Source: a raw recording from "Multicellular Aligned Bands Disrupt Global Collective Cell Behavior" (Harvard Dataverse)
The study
The authors confine primary pig aortic valve interstitial cells to circular collagen islands, nominally 400 µm across, microcontact-printed on ~20 kPa polyacrylamide gels, and examine collective cell behavior over days in culture. The cell type is inferred from the paper; the files are unlabelled.

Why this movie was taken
It is one of several islands imaged daily under calcium depletion, with EDTA, a calcium chelator, present from either 24 or 48 h after seeding; untreated islands were imaged in a separate experiment. Here 1 mM EDTA was used from 48 h to the end; addition is inferred to come just after frame 1, making that frame the only pre-treatment view. Single-panel grey 20x phase contrast, no fluorescent marker; 0.70 µm per pixel, field 694 µm. Three frames at one stage position: culture day 2 (0.0 h), day 3 (23.2 h) and day 4 (46.9 h). Single cells cannot be followed between frames. Focus, contrast and position vary between visits and frames are not registered, so whole-field shifts are not cell movement. Images were binned 2x2, background-flattened and shown at one fixed contrast.

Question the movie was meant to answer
Do the arrangement and shape of the cells, and their coverage of the island, change over the two days after calcium depletion begins, and if so how?

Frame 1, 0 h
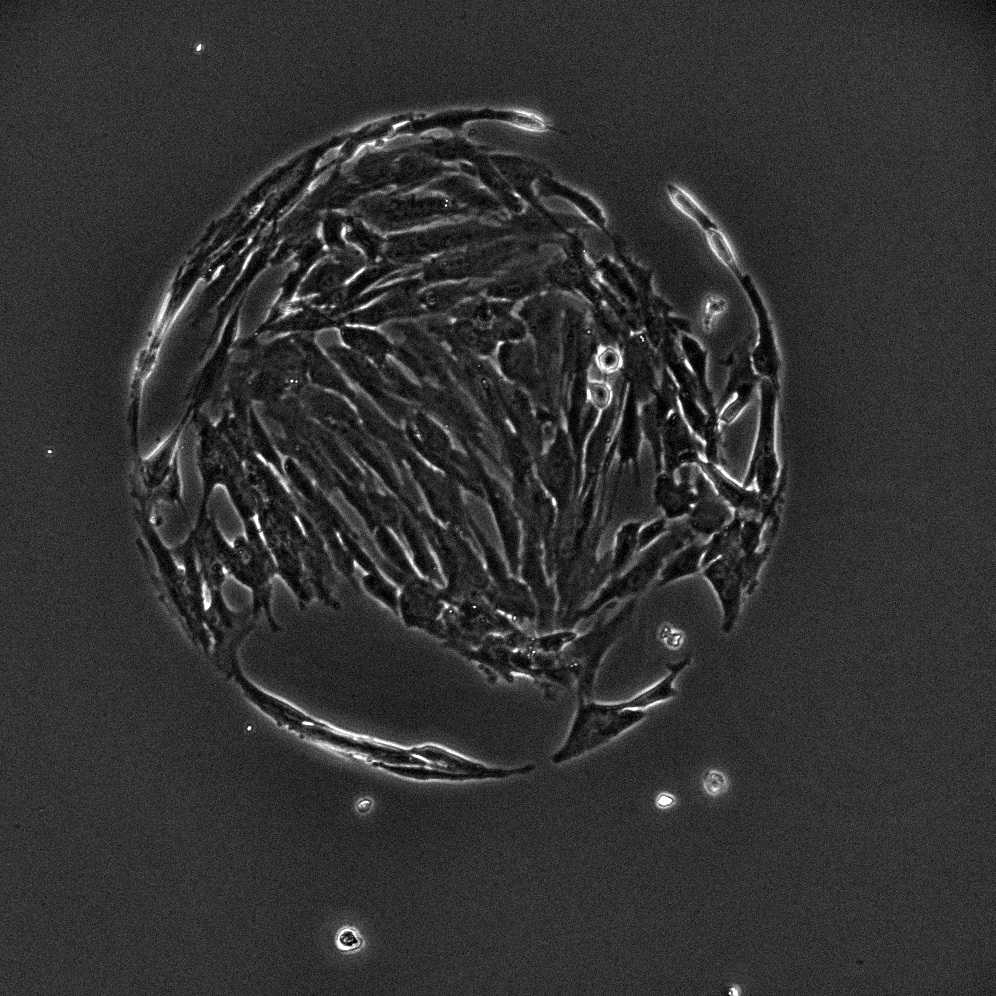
Valve interstitial cells, the fibroblast-like cells that maintain and remodel the aortic valve leaflet, are confined here to a collagen disc on a soft gel. Integrins anchor their actomyosin to the collagen, while calcium-dependent cadherins, probably N-cadherin and cadherin-11, couple neighbours so that tension can pass across the group. The bare gel offers no adhesion, so the collagen border sets where cells can spread. EDTA should weaken cadherin bonds, testing whether this arrangement depends on them. Because standard media contain nearly 2 mM calcium, 1 mM probably depletes it only partly, and integrins, which also need divalent cations, could be affected.

Before treatment, the cells form a mostly continuous but incomplete sheet. Spindle-shaped interior cells align with their neighbours in a fan that converges toward the lower margin, while rim cells bend along the collagen border as thin arcs. Coverage is broken by a large crescent between the sheet and the lower rim strand, an opening at the upper right, and slits inside the rim. The sheet's ragged inner edge and taut bridging cells suggest contractile pulling, but patchy seeding could also leave such gaps. Two rounded cells in the sheet may be dividing or detaching; one frame cannot tell.

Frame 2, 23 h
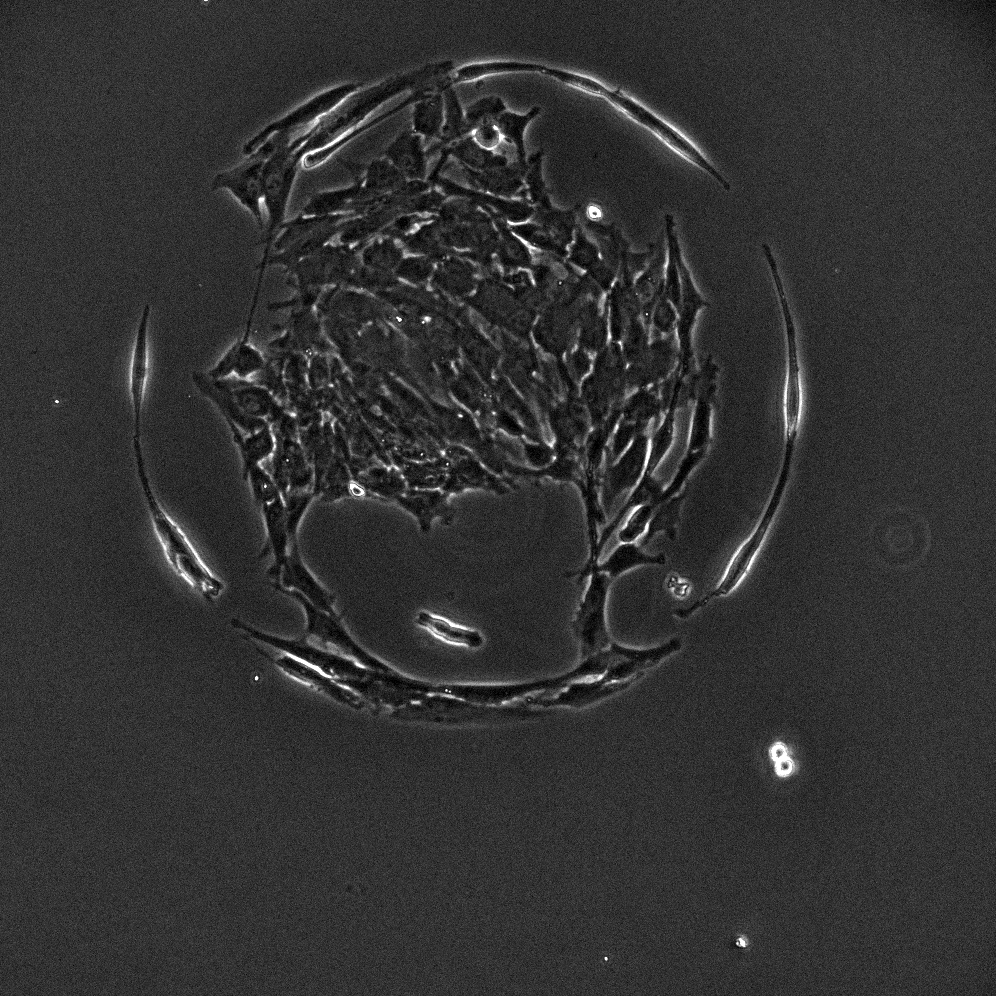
The sheet has drawn away from much of the collagen border but remains one cohesive body, so its links to the rim, and probably its own hold on collagen near the edge, have given way more than cell-cell bonds inside it. Left and right rim cells are now isolated, slender arcs that still grip the border, separated from the sheet by open collagen. The lower gap has deepened from about 85 to 130 µm at its widest, a lone spindle lies inside it, and the cells beyond form a thicker, continuous band joined to the sheet by two narrow cellular pillars. Cells now cover about three-fifths of the disc, down from about four-fifths. Smooth concave edges between the anchors, and a thread-like bridge at the upper left, suggest sustained actomyosin tension, strengthening the contractile reading of the earlier gaps.

Many upper cells are now compact and polygonal, and the fan is less ordered, although oblique spindles persist centrally. Fibroblasts confined to discs make a similar spindle-to-compact change without a chelator, and they condense inward on soft substrates when contractility and cell-cell adhesion are both present (PMC8478414). Residual calcium may therefore preserve enough cadherin bonding here for tension to pull the sheet inward. Cell loss could also reduce coverage, and without an untreated island, spontaneous contraction cannot be separated from an EDTA effect.

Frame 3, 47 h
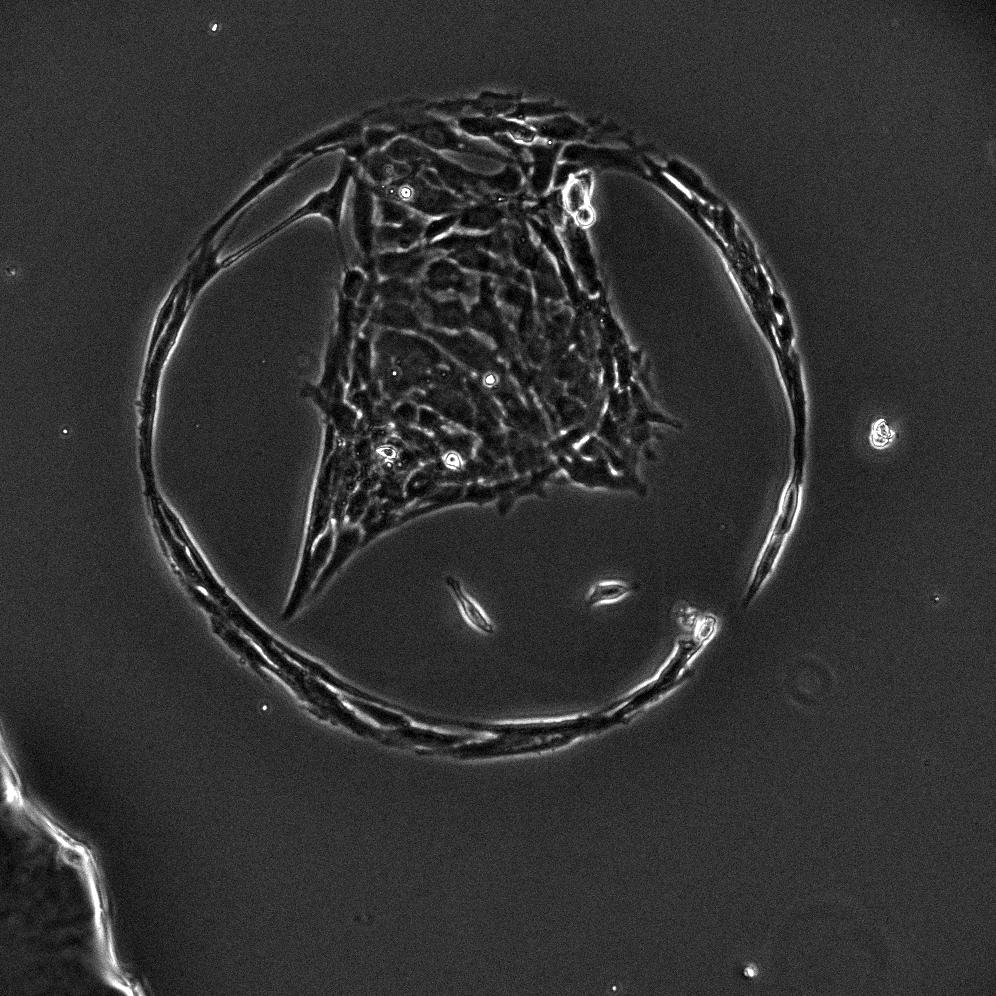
The valve interstitial cells have largely separated into two tissues: a nearly closed rim bundle and a smaller sheet hanging from its upper part, with one slender cell still tethering the two at the upper left. The isolated side arcs have become a multicellular band of elongated, aligned cells, broken only at the lower right. Migration along the border, cells released from the lost pillars, spreading or division could have supplied them. Rim cells therefore still grip collagen, and integrin adhesion has not failed generally.

The sheet has shrunk from about 41% to 29% of the disc and both lower pillars are gone. Total coverage fell less, to about half, because the rim filled in. The sheet's left side ends in a taut point where the left pillar stood, some 13 µm short of the rim bundle, so that pillar probably let go at its rim end. The left and lower edges are mostly smooth, fitting continued actomyosin pull that broke or released the links. Inside, compact cells keep close borders, so 1 mM EDTA has not dispersed the group; residual calcium or cadherin-independent contacts may hold it. Two lone spindles lie on the bare collagen. Rounded, bright bodies on the sheet and rim may be dying, detaching or dividing cells, so cell loss is possible but not shown. Without an untreated island, EDTA's share remains unknown.

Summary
Valvе interstitial cells pull on collagen through integrin-anchored actomyosin, and cell-cell contacts pass that tension across the group. The bare gel confines them to the disc. At 0 h they formed a mostly continuous sheet, with spindle cells in a converging fan, rim cells bent along the border and gaps already open. By 23.2 h the sheet had drawn inward, leaving isolated side arcs, a deeper lower gap and two cellular pillars to the lower rim. Many upper cells had become compact and polygonal. By 46.9 h the pillars were gone. A narrower, still cohesive sheet hung from the upper rim, while rim cells formed a nearly closed multicellular bundle. The best reading is that contraction overcame the sheet's lateral and lower anchorage while rim adhesion and cohesion within the sheet persisted. Fibroblasts on soft substrates can condense in this way without a chelator, given contractility and cell-cell adhesion (PMC8478414). Residual calcium or cadherin-independent contacts may explain the cohesion. Cell loss could also have reduced coverage, and EDTA's contribution is unknown.

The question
The movie answers the question partly. Arrangement, shape and coverage all changed. From 0 to 23.2 h the fan became less ordered, upper cells became compact and the sheet left much of the border. From 23.2 to 46.9 h it narrowed further and the rim cells joined into an aligned bundle. Coverage fell from about 80% of the disc to 60% and then to roughly half, each within about 5 points. The second drop was small because the rim filled in while the sheet shrank from about 41% to 29% of the disc. Cells did not disperse, as complete loss of cell-cell adhesion might predict. Gaps at 0 h may mark retraction already under way or patchy seeding. Three other islands given EDTA from 48 h differ: one that also had gaps at 48 h formed a ring and a retracted sheet, but two others stayed almost fully covered. Retraction is therefore not a uniform result of EDTA, and starting coverage may matter. In two islands given EDTA from 24 h the cells mostly separated into spindles by about 71 h, so contacts made before treatment, or the shorter exposure here, may explain this sheet's cohesion. Daily frames and no untreated control leave the cause and exact sequence unresolved.

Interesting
1. Rim cells rebuilt a nearly complete ring while the sheet retreated, and the island outline stayed about 475 µm across. Cells may be guided by the curved adhesive border and hold it strongly. I am confident of the pattern but not the mechanism. Time-lapse with labelled nuclei, division markers and border shapes of different curvature would test it.

2. At 46.9 h the sheet's left and lower-left edges are mostly smooth, whereas its right edge bears short spikes. Smooth edges may carry tensed actin cables, and spikes may be protrusions or retraction remnants. My confidence is moderate. Actin and phospho-myosin staining, live edge imaging and laser cutting could distinguish these.

3. Exposed collagen was not refilled by the sheet, and only isolated, small cells lay there. Tension may suppress spreading, or contraction may have stripped or altered the collagen. This is a guess. Imaging labelled collagen, reseeding the gaps and inhibiting myosin would separate these possibilities.

